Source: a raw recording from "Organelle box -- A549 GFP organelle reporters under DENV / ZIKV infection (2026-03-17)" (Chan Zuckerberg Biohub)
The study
Live human A549 lung adenocarcinoma cells, each well carrying one GFP-tagged organelle marker, were imaged in 3D every 6 h on a spinning-disk confocal, either uninfected or after dengue or Zika virus was added.

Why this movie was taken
It is one field of several from the dengue well C2, part of a collection for comparing organelles between conditions; it was not chosen for what it shows. Left panel: GFP-tagged H2BC21, a chromatin marker, as a maximum projection that may not span the cells' whole depth (gamma 0.7; the brightest parts can saturate). Right panel: label-free phase of the same field, one plane, reconstructed from brightfield. Scale 0.353 µm per pixel. There are five frames, at 0, 6, 12, 18 and 24 h after the first; filming began a few hours after virus was added, and the dose is not given. No channel reports which cells are infected. Cells can move, divide or detach unseen between frames. Contrast is fixed; bleaching, drift and focus are not corrected. Fields of one well may overlap and are not independent replicates.

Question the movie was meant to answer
Do the chromatin, nuclear shape, cell number or cell appearance change over 24 h in a well given dengue virus, and if so, how?

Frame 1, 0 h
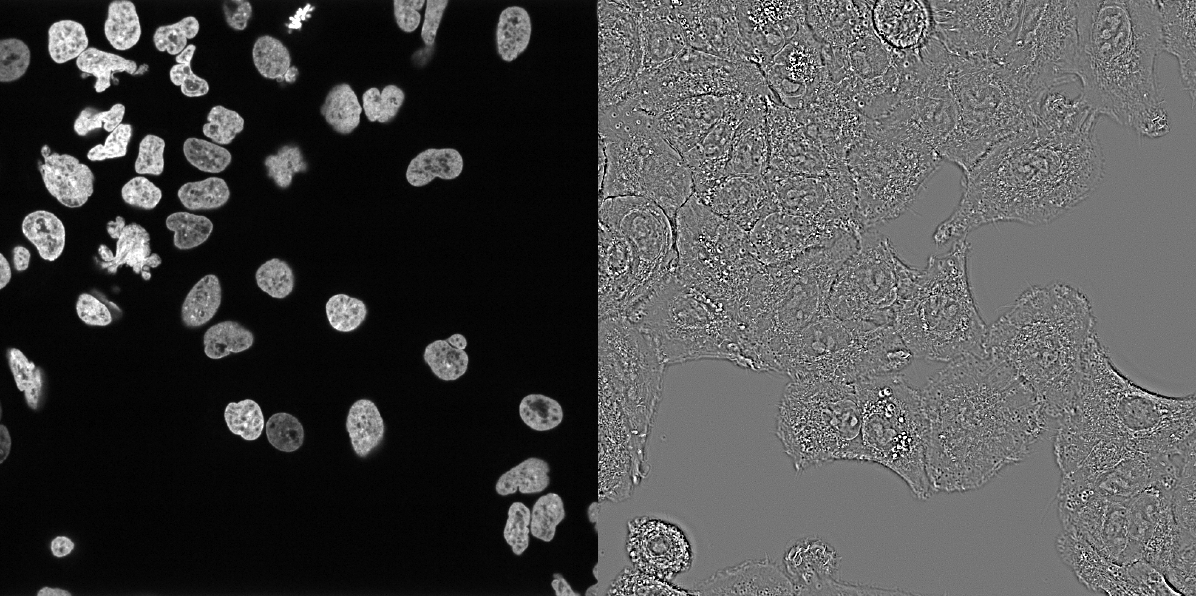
These A549 cells form a spreading epithelial sheet with open edges, and most are in interphase a few hours after dengue virus was added. H2BC21 is a core histone that wraps DNA into nucleosomes, so its GFP tag reports where chromatin lies and how densely it is packed; the dark holes inside nuclei are mostly nucleoli and other chromatin-poor space. Dengue is known to copy its RNA on endoplasmic reticulum membranes in the cytoplasm, so any effect on chromatin would probably be indirect, through stress and interferon signalling, cell-cycle changes or death, although its capsid protein can enter nuclei and bind histones in other work.

One cell is in mitosis, with its chromosomes compacted into a bright, ragged plate inside a rounded body, so division is still going on. Many nuclei are smooth ovals, but others are lobed or notched, and one carries a cluster of blebs. Faulty chromosome segregation in this aneuploid cancer line could explain these shapes. Being present so early, they are a baseline and cannot be credited to the virus. A rounded, granular cell with a small nucleus, off the main sheet, may be dying or poorly attached. Nothing here identifies infected cells.

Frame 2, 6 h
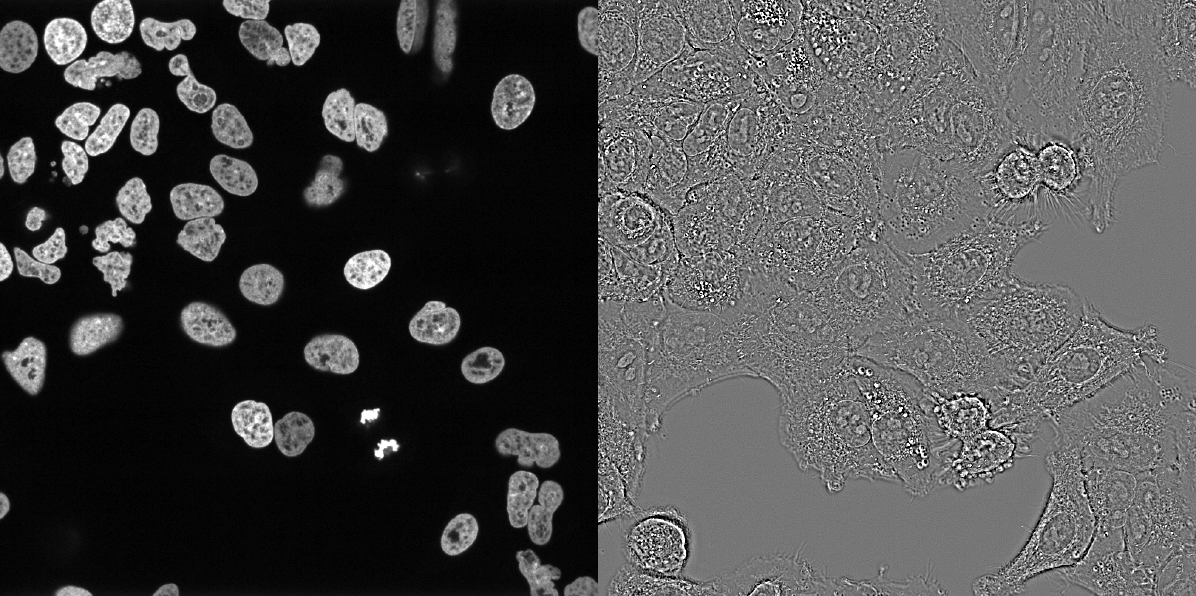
Cells are still completing the cycle, so dengue exposure has not arrested division across this field. Near the lower sheet edge, one cell has separated its chromosomes into two compact, bright H2BC21 masses, each in its own rounded body, which fits late anaphase or telophase. A second rounded, paired cell, with retraction fibres holding it to the substrate, also looks like a division. Each half holds only a faint, blurred streak of H2BC21, so its chromatin probably lies mostly outside the imaged depth of these tall cells. The cell in mitosis at 0 h is no longer rounded up, so it probably finished too.

Where the heavily blebbed nucleus lay, there are now two ragged nuclei and a nearby micronucleus-like body. The two carry nearly equal H2BC21 signal that together matches the earlier nucleus, which favours division, perhaps with missegregated chromosomes, over random fragmentation or neighbours moving in. Most other nuclei keep open, patterned interphase chromatin, without widespread condensation or obvious cell loss.

The detached-looking rounded cell keeps its body, but its nucleus has given way to a faint haze. Its chromatin has more likely moved out of the imaged depth than been lost, so death remains unproven.

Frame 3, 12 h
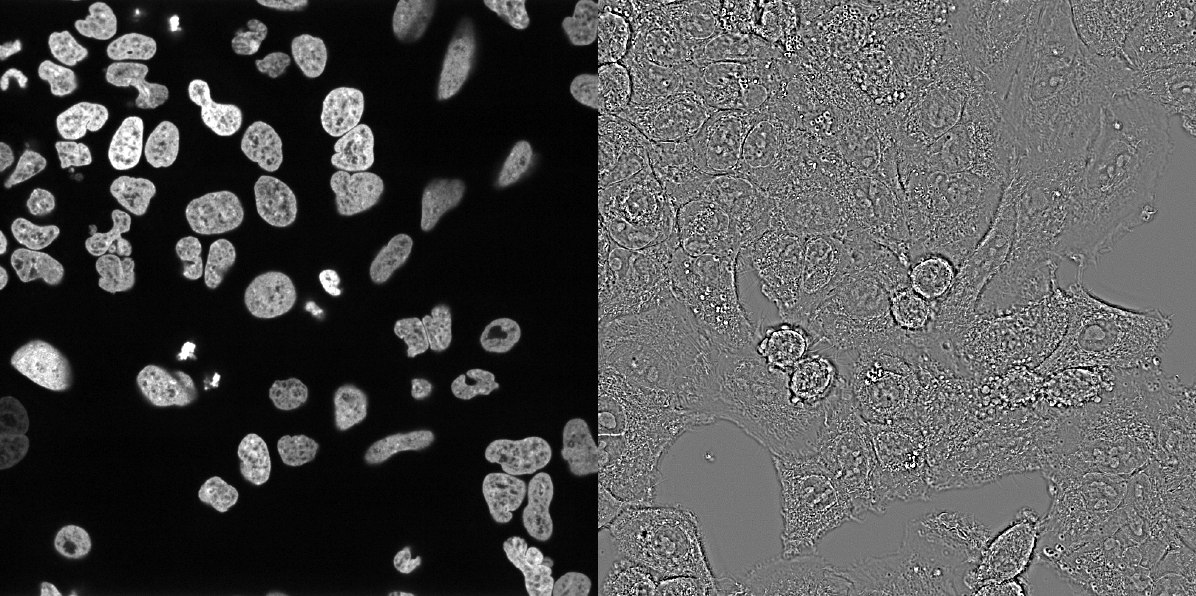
Proliferation is outpacing any loss 12 h into filming, with several cells dividing at once. In the middle of the sheet, one rounded pair holds two fully compact H2BC21 masses, late anaphase or telophase, with small chromatin pieces beside one that could be lagging chromosomes. A nearby rounded pair has small, bright nuclei, probably daughters starting to decondense. Compact chromatin in rounded bodies at the top and left sheet edges probably marks two more divisions.

Some divisions were passed unseen. In the lower sheet, a dim nucleus ringed by refractile granules has become two equally dim nuclei, each with granules beside it. Its H2BC21 signal rose before this and was then shared about evenly, as expected of replication followed by division.

The 6 h anaphase site now holds flat cells with interphase nuclei. Near where the almost signal-free pair stood, elongated H2BC21-positive nuclei lie in spread cells, supporting chromatin outside the imaged depth. The two ragged nuclei probably persist as lobed, folded ones, so misshapen nuclei need not mean death.

My suspicion that the isolated rounded cell was dying is weakened: a flat cell with a patterned nucleus occupies its place, although a neighbour could have replaced it. No dengue-specific chromatin change is evident.

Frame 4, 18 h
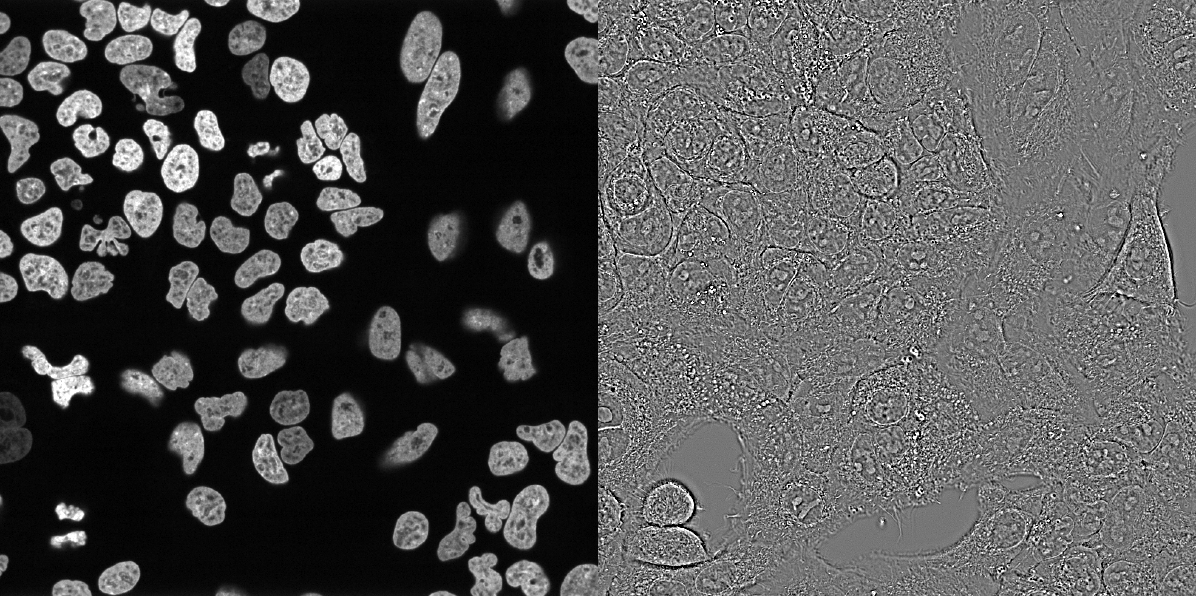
The sheet keeps proliferating, and many cells have divided between frames. In the upper middle, three large, touching nuclei have given way to six of about half the area, and two large nuclei beside them to two pairs. Total H2BC21 is nearly conserved in both groups, so these were probably G2 nuclei shared between daughters, rather than neighbours rearranging. The two rounded pairs from 12 h have flattened, and patterned interphase nuclei occupy their sites, so those divisions probably finished.

New divisions are under way. Beside the shrinking lower-left gap, two parallel, compact H2BC21 plates sit in rounded sister cells, which fits late anaphase or telophase. They stand where the cell I had suspected of dying at 0 h was followed by a flat one, so whichever cell holds that place is cycling. Two small, bright, ragged nuclei in the upper sheet are probably newly formed daughters decondensing. At the left edge, two bright, lobed, touching nuclei replace one large bright nucleus with a similar total signal, probably another recent division that has already flattened.

Lobed and fragmented nuclei persist, including one still many-lobed with micronucleus-like bodies nearby, so abnormal shape remains compatible with survival. Crowding may also deform nuclei. There is no widespread pyknosis or cell loss attributable to dengue, and infected cells remain unidentified.

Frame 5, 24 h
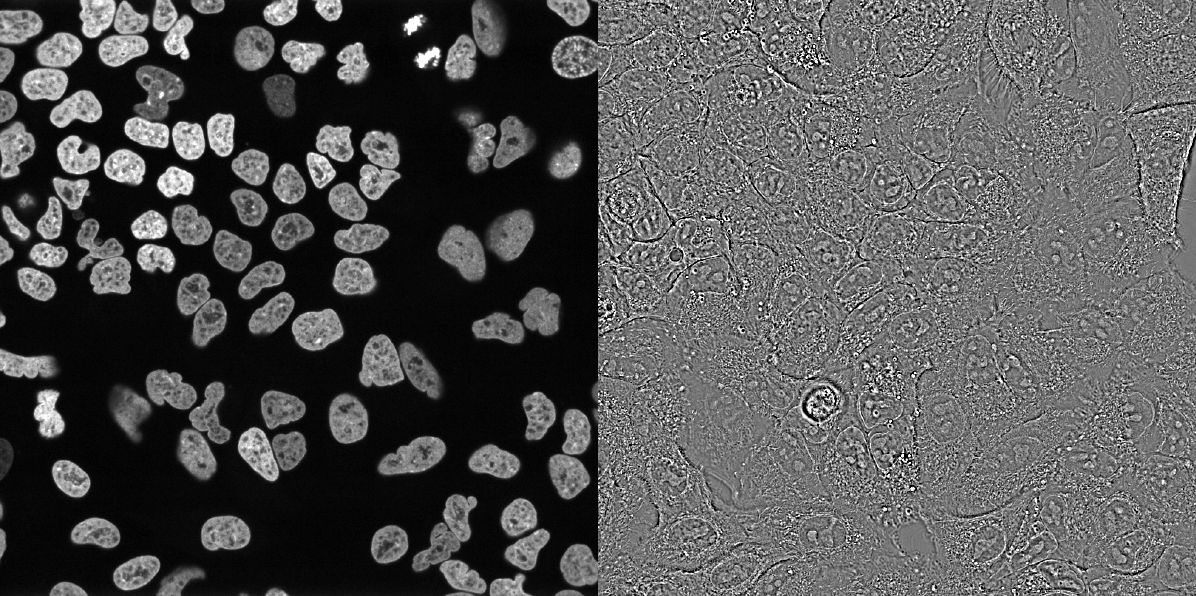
The sheet is still dividing at 24 h and has nearly sealed its lower gaps, so growth and spreading continue. Near the top, two compact, ragged H2BC21 masses fit late anaphase or telophase. A large round nucleus at the right edge has broken up into many bright chromatin granules, unlike its neighbours, and is probably entering prophase. The 18 h plates have given way to oval interphase nuclei in flat cells. The two small ragged nuclei seem to have become larger, dimmer ovals, supporting daughters that decondensed. Left of centre, a large nucleus has been replaced by two small, bright ones of nearly equal signal, probably another unseen division.

The many-lobed nucleus persists, and a dim, folded one has gained bright foci, which may be local compaction or overlapping folds; its total H2BC21 has not fallen. In the lower sheet, a small, rounded, refractile body about 12 µm across has appeared over an interphase-like lobed nucleus. It is probably a dying or detached cell resting on the sheet, with its chromatin lost or above the imaged depth.

Over 24 h, no widespread chromatin collapse or cell loss appears. Without an infection marker in this field, subtler dengue effects, or low infection, cannot be excluded.

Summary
H2BC21, packed with DNA into nucleosomes, lets chromatin report the cell cycle: open and patterned in interphase, compact and bright in mitosis. Dengue is known to replicate on cytoplasmic membranes, so nuclear effects would probably be mostly indirect, although its capsid can bind core histones in liver cells (PMC3164731).

A549 cells divided throughout. One mitotic cell was present at 0 h, and separated chromosome masses appeared at 6, 12, 18 and 24 h, with probably four divisions in view at 12 h. Other divisions fell between frames: large nuclei gave way to pairs about half their size that shared nearly the same total H2BC21. Visible nuclei roughly doubled, from about 50 to about 100, and bare substrate fell from about a quarter of the field to almost none; migration and spreading contributed.

Lobed and blebbed nuclei were present from the start, and some persisted. The place of the rounded cell I suspected of dying at 0 h held a flat cell at 12 h and a dividing one at 18 h. One small rounded body at 24 h is a possible death.

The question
Partly answered. Cell number about doubled, and the sheet became denser and more continuous. Chromatin cycled between mitotic compaction and decondensation (6, 12, 18 and 24 h), but most interphase nuclei kept their patterned texture, with no widespread condensation or fragmentation. Strongly lobed nuclei were about one in seven at both 0 and 24 h, so they did not become more common. Cell appearance changed mainly through spreading, crowding and mitotic rounding.

No dengue effect stands out. Nuclei also about doubled in 24 h in two uninfected fields, and rose 1.7- to 2-fold in three other fields of this dengue well; lobed nuclei occurred in both wells. These few fields from one well each are not a proper test. In heavily dosed A549 cells, lower levels of mitotic proteins at 28 h suggested a block in G2/M or mitotic exit (PMC3966871); here cells kept passing through mitosis. The dose is unknown and no marker shows infection, so few or early infections, slower growth in some cells or later death could be missed.

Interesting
1. Nuclei in the crowded upper-left sheet had smaller outlines than those of spread cells at the right at 18 h (median about 132 against 165 µm²), but the gap had narrowed by 24 h (141 against 156 µm²). Recent divisions may explain much of it, and crowding some. Measure 3D nuclear volume and DNA content against local density, in uninfected wells too.

2. The heavily blebbed nucleus at 0 h was probably succeeded by two ragged nuclei at 6 h, which shared its H2BC21 about equally; one still looks many-lobed at 24 h, with micronucleus-like bodies nearby at 6 and 18 h. Division is likely, missegregation a guess. Ruptured micronuclei can recruit cGAS and start interferon signalling, though rupture alone is not enough (PMC9894866), which could confound antiviral readouts. Image every few minutes and stain lamin, cGAS and interferon-response markers.

3. In the lower sheet, a dim nucleus ringed by refractile granules became two between 6 and 12 h. Both probable daughters stayed dim to 24 h and had granules beside them, while their brighter neighbour stayed bright. Nuclear brightness may therefore be largely an inherited reporter level, rather than compaction or infection. Lineage is fairly sure, the cause is not. Track densely, then compare H2BC21 with a DNA stain and dengue NS3.

